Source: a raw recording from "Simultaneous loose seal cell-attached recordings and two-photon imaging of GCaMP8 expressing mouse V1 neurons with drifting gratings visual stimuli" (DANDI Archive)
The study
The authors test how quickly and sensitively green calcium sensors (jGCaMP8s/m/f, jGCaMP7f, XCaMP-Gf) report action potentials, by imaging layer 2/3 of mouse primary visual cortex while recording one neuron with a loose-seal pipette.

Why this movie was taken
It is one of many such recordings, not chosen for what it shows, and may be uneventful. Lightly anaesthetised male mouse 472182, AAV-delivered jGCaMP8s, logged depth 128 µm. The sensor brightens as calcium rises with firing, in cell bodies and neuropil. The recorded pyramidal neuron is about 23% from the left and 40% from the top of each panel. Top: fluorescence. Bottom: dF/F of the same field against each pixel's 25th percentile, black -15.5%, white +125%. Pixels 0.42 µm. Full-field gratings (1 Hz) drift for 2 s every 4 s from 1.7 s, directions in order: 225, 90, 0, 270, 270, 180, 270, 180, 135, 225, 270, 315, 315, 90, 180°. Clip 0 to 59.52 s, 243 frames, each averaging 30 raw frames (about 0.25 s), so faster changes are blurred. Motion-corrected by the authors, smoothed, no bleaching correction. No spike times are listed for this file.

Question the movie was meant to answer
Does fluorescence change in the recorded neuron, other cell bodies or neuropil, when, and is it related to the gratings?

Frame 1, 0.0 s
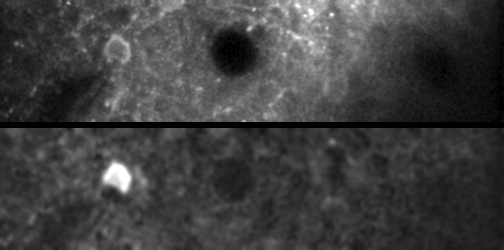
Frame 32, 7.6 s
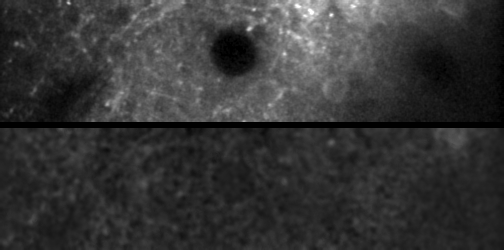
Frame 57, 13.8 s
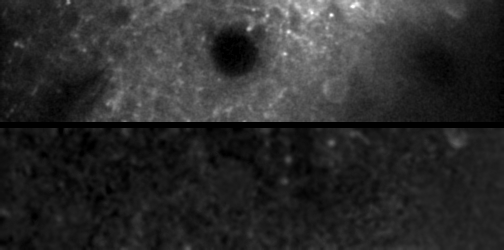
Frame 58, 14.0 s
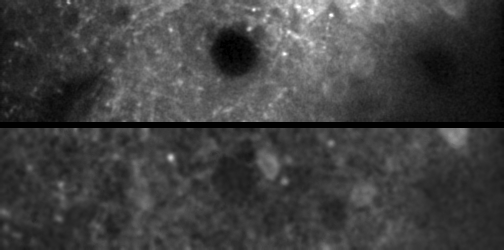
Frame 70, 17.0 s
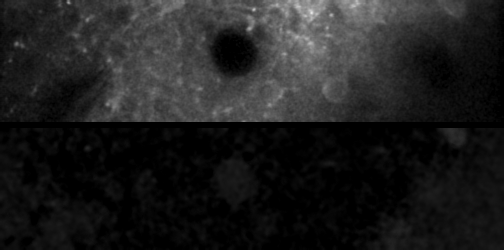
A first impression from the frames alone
The later flares beside the recorded soma sit where the dark crescent was at 0.0 s, so they may be the recorded neuron after it moved. Seen: at 0.0 s the soma is strongly bright in dF/F, with a dark crescent on its lower edge that is much weaker by 1.5 s. The rounded signals at 23.1-24.6 s and 29.8-30.0 s are centred on that crescent, about half a soma diameter below the original centre, and are nearly soma-sized. Established: dF/F against a fixed-pixel baseline makes paired bright and dark zones when an object moves, and whole-field registration does not correct local movement under a pipette. Inference: the cell or pipette tip may have shifted or relaxed early on, leaving part of the recorded soma in the crescent's place. The notes' conclusion of no later event would then be an artefact of watching the old outline. If so, the neuron was active in both 180° trials. A neighbour filling space freed by the pipette is also possible.

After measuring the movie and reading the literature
The later flares come from a separate neighbour
The recorded nerve cell did not move sideways and showed no clear activity after the first few seconds, and the later flashes beside it came from a smaller, separate structure, most likely a neighbouring cell between it and the glass pipette.

The loose-seal voltage, a z-stack and the raw 122 Hz frames were not available, so which cell spiked is untested. What the pixels can decide is whether the recorded neuron shifted into the place of the later flares. It did not shift sideways.

At the start the recorded soma is a bright ring around a dark nucleus, fading over about 3-5 s. A patch at its lower-left rim stays dim. Flares from 23.1 and 29.8 s sit on that patch, about 6.4 µm from the ring centre. Places and times in the observation hold. The dark crescent is weaker than claimed: +4.7% in frame 1, only 2.2 SD below its neuropil prediction.

A moving cell should take its hollow with it. The hollow lies within 2 px of (117,50) in 243 of 243 frames, and a deliberately shifted image was found where it should be. The pipette shadow and soma box were offset by only 0.7-1 px early on; the idea needs about 15.

The two signals are also separate. In 0 of 7 runs when the site passes 5 SD does the upper soma pass 2 SD, and while the soma fades from 24.8 to 2.8 SD the site never passes 0.8 SD. The runs are not all independent. The flare is 8.8 µm across against 11.7 µm for the soma, with 18% of it overlapping. In three other recorded cells, 24 of 24 ring responses reached at least 7 of 8 sectors, so a flare confined to one rim is unusual for a recorded soma.

Some measurements pull the other way. Ring sectors bordering the flare rise with it (5.8-7.0 SD at frame 95), which I attribute to blur and overlap. Outside the main peak, the right rim correlates 0.48 and the upper ring 0.25 with the site. No complete second ring is seen. A separately signalling bleb of the recorded cell is therefore kept at 8%.

The best explanation (inference, about 85%) is a neighbouring cell or thick process between soma and pipette. It is not reliably driven by 180° gratings: the third trial is silent. Frame averaging and smoothing could blur the shared edge but could not make two footprints with opposite activity.

The earlier conclusion of no later event in the soma stands at about 0.25 s resolution: the upper soma never exceeds 2.2 SD after frame 25, though single spikes could be missed.

The source passages read do not mention this. Contamination by an active neighbour, recognised by a mismatched footprint, is known (PMC8815790). All that is left is a caution for one file: the pipette apex abuts the flare, so its spikes should be checked against both structures.

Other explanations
1. Soma moved into the crescent (first reader): about 2%. Against: hollow in place in 243 of 243 frames, smaller flare. For: only the early offsets of 0.7-1 px.
2. A part of the recorded cell (bleb or indented membrane at the pipette) signalling on its own: about 8%. For: it touches the ring and the pipette apex, and correlates weakly with some of the ring. Against: silent while the soma was at 2.8-24.8 SD; rings respond nearly all round in 24 of 24 responses elsewhere.
3. A tangle of neuropil or other unresolved source: about 5%. Against: compact, and 22 SD above the neuropil regression. A single thick process is part of the leading reading.
4. Motion, focus, averaging or display artefact: under 1%. Averaging 30 frames can hide fast timing or jitter but cannot create two separate footprints with opposite activity. Smoothing (0.7-1.7 px) can explain overlap at the shared edge, not a 15 px offset. Rigid registration cannot shift one cell alone. The 25th-percentile baseline does not affect the flare, which is also in the fluorescence panel. An axial shift is not directly testable, but the hollow and texture persist (soma-box match 0.95 or better from frame 11).
Dark crescent: most simply a patch that did not brighten, with weak neuropil coupling (slope about 0.6), beside a very bright soma; a contribution from the 1 px pipette drift is possible. Its cause is not proved.

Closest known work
Nearest: PMC8815790 (TUnCaT; passages opened), false transients in a neuron's trace from an adjacent active neuron, recognised because the spatial profile does not match the neuron. Same: that very test identifies the flare here. Differs: no pipette; a trace-unmixing method. Left as new: only that this one file has such a source at the pipette contact.
PMC8060029 (GCaMP6 cell-attached ground truth; passages opened): same kind of experiment; excludes recordings for motion and other faults. The passages treat neuropil, not a discrete neighbour.
PMC5584670 (not opened; abstract opening in search): pipette penetration deforms tissue and moves target cells, the first reader's premise.
PMC10060165 (source; passages opened): neuropil correction only in the passages read.

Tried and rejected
FFT registration failed on an unsupported argument; replaced by local normalised cross-correlation with an injected-shift control and a per-frame hollow fit with its own control. Reliable 180° driving of the flares was rejected: strong in trial 1, weaker on an already raised signal in trial 2, absent in trial 3, and runs outside 180° trials. A below-baseline crescent was not found. Complete independence of site and ring in frames 92-136 could not be claimed, because of weak residual correlations.

